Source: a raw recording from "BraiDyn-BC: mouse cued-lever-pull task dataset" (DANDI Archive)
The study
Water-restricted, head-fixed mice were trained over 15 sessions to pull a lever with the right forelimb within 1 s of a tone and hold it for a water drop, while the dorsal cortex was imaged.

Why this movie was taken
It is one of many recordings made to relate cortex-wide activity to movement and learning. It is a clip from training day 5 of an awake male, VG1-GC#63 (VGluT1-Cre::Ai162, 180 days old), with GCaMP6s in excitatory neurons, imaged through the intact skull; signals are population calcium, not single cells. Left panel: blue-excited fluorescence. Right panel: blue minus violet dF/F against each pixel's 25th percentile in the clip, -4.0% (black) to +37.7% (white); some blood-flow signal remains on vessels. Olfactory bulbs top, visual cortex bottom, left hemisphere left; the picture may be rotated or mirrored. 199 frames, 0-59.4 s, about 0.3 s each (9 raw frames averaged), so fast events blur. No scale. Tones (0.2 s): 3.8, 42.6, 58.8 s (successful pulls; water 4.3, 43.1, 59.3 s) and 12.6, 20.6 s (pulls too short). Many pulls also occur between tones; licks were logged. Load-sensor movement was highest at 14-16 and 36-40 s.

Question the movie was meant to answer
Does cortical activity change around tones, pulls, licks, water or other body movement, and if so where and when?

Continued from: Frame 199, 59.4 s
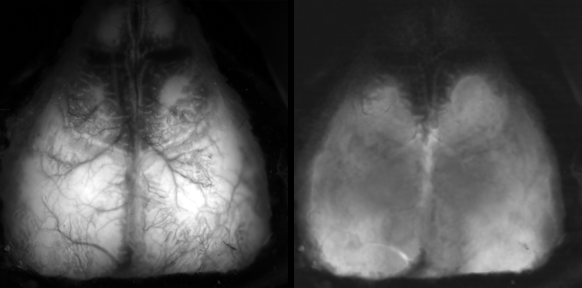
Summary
Calcium in VGluT1-expressing excitatory neurons shows the dorsal cortex switching between shared lows and a few recurring coactive patterns, most of them tied to the animal's own lever pulls. All 16 pull bouts that began outside ongoing activity, cued or not, came with a rise. Some were frontal and lateral, probably motor with orofacial or whisker cortex (0.6, 24.0, 26.1 s); others were wider, several led by posterior, probably visual, cortex (29.4, 33.0, 50.4, 54.6 s). Three strong bursts had no pull or lick: nearly cortex-wide at 3.3 and 27.9 s, frontal-lateral at 42.0 s. In these, central cortex, probably limb or trunk somatosensory, joined least. Central cortex instead followed body movement: its 2 s averages track the load sensor closely (r about 0.9), and it dominated after trials and in strong movement (5.4, 14–15, 36.6–39.6, 44.1 s). Smaller one-sided pairs of lateral and medial frontal activity (1.5, 49.5 s) suggest linked whisker sensory and motor areas. The olfactory bulbs trailed central cortex by about 0.3–0.6 s. Vessel flashes are local vascular or motion signals; the image shifts too little to explain the tissue peaks.

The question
Largely yes, for movement. Cortex rose within one frame or so of pull onset, by about 9 percentage points on average against 2–3 at random times; the same mouse on day 2 shows the same relation. Cued trials rose 0.3–0.4 s after the tone, just after the pull and, at 4.2 and 59.1 s, around or before the water. Uncued pulls gave comparable or larger bursts, so the tone is not needed, and pulls without licks (26.0, 29.3, 47.0, 52.5 s) show that licking and water are not needed either. In another mouse of this line, ten missed tones brought no consistent cortex-wide rise. A tone or reward contribution within trials still cannot be separated, because the events overlap and 0.3 s averaging blurs them. Frontal-to-central shifts occurred without water (13.2–15.3 s) and without a tone (33.3–34.5 s). Five tones in one mouse cannot show learning.

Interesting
First, the 3.3, 27.9 and 42.0 s bursts came with no logged pull or lick. Brief arousal, face movement or intrinsic synchrony could cause them; two fell about half a second before a tone, but other tones had no strong one, so anticipation is unproven. In the same mouse under anaesthesia, broad events sparing the central patches also appear, so movement is not essential. Abnormal synchrony is worth excluding: such events exceed 10% dF/F in some GCaMP6 lines, but are usually weak or absent in visual cortex and were not seen in seven Slc17a7-Cre;Ai95 mice [PMC5604087]. Confidence is low. Electrical recording with pupil and face video would help.

Second, the bulbs' lag behind central cortex recurs on day 2. Sniffing after movement may drive it, but fast sniffing excites some mitral and tufted cells and inhibits others [PMC6030445], and slow blood-flow signal is possible. Recording respiration and imaging GFP mice would test it.

Third, posterior cortex was intensely active in several pull bursts, but the stronger side changed (left at 29.4 s, right at 50.4 and 54.6 s). Eye movement or changed visual input could bias one hemisphere. I am moderately sure of the asymmetry, not its cause. Eye tracking, darkness and retinotopic mapping would test it.

